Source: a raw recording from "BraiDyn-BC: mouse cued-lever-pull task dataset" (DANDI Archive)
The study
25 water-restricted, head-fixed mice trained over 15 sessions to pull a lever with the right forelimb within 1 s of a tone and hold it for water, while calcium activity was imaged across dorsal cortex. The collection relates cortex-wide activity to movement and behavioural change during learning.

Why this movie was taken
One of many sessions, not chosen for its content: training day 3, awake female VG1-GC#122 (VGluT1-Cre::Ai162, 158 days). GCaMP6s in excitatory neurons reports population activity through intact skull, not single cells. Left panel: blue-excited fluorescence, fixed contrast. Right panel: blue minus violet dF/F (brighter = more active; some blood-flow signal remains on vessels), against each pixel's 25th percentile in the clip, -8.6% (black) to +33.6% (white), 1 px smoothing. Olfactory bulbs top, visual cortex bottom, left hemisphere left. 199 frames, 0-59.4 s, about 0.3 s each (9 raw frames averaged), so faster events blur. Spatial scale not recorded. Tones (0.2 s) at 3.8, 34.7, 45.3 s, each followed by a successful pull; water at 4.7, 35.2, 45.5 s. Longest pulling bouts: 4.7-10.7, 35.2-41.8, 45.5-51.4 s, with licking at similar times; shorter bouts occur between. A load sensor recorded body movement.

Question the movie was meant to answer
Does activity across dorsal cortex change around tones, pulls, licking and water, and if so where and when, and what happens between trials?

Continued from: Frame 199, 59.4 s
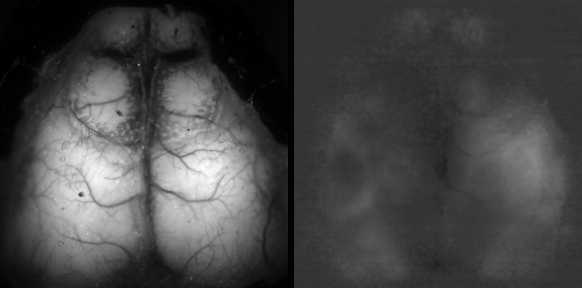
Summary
Cortical excitatory neurons, linked by thalamic, long-range and callosal connections, form networks that take turns and usually engage both hemispheres. GCaMP6s reports their pooled activity. Broad excitation rose by 3.6 s and collapsed by 4.5 s. Similar bursts met the other tones (34.5, 45.3 s) but also occurred uncued, at seven of eleven self-initiated pulls (such as 21.6 and 55.5 s) and five times with no pull, lick or tone (1.8, 17.1, 29.7, 30.6, 33.6 s). Preparation for action and shared arousal or thalamic drive are likely sources.

After water, frontolateral cortex, probably tongue-jaw motor cortex, rose briefly (5.1, 35.7, 45.9 s), then limb and trunk somatosensory cortex dominated all three bouts (5.7, 36.3, 46.8 s), probably through limb feedback and bracing. Activity shifted toward visual cortex around 10.7-12.0, 43.2-43.8 and 51.9 s. Between bouts, barrel and medial frontal cortex, probably a whisker sensorimotor network, repeatedly rose around quieter limb territory (12.6, 44.7, 55.2 s). Limb activity was stronger on the left, most in the first bout, but right lateral somatosensory cortex dominated at 59.4 s.

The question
Partly answered. A broad, visually weighted crest meets each tone, then falls around the pull and water. Frontolateral cortex follows licking onset and water within 0.4-0.7 s, and limb cortex is active during pulling and licking (5.7-9.6, 36.3-41.4, 46.8-50.7 s). The crests begin before, or cannot be separated from, the tones and resemble uncued bursts, so tone-specific drive is unproven; in another mouse of the dataset, eight missed tones brought no consistent broad rise. No selective left forelimb response marks pull onset. Licking, water and pulling overlap. Limb activity tracks the load sensor (rank correlation 0.72 over 2 s bins), whereas the bursts do not, so gross movement does not explain them. Between trials cortex remains highly active and many bursts accompany uncued pulls. Three successful trials, 0.3 s averaging and no whisker or face record limit causal conclusions.

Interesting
First, the olfactory bulbs do not simply oppose cortex: they tend to brighten about 0.9 s after cortical bursts (32.4 s). The correlation is near zero at no lag and 0.40 at that delay, and a delay of about 0.6 s appears in two other task movies. Sniffing or slow blood signal could cause it. Nasal airflow recordings with GFP-control imaging would test this.

Second, limb cortex dips slightly below reference while the probable whisker network rises (44.7, 55.2 s). Local inhibition or lost limb feedback could cause this. The pattern is fairly certain; the mechanism is not. Whisker and limb tracking, interneuron imaging and local silencing would separate these explanations.

Third, brief cortex-wide bursts often engage limb territory least, and its weak patches then outlast the collapse (22.5, 32.1 s). Shared drive may reach limb circuits differently. Abnormal synchrony, reported in some GCaMP6 mouse lines, is a less certain alternative: those events were typically absent from visual cortex (PMC5604087), whereas several bursts here are strongest there. Pupil and face tracking, electrophysiology and a different indicator line could distinguish these.

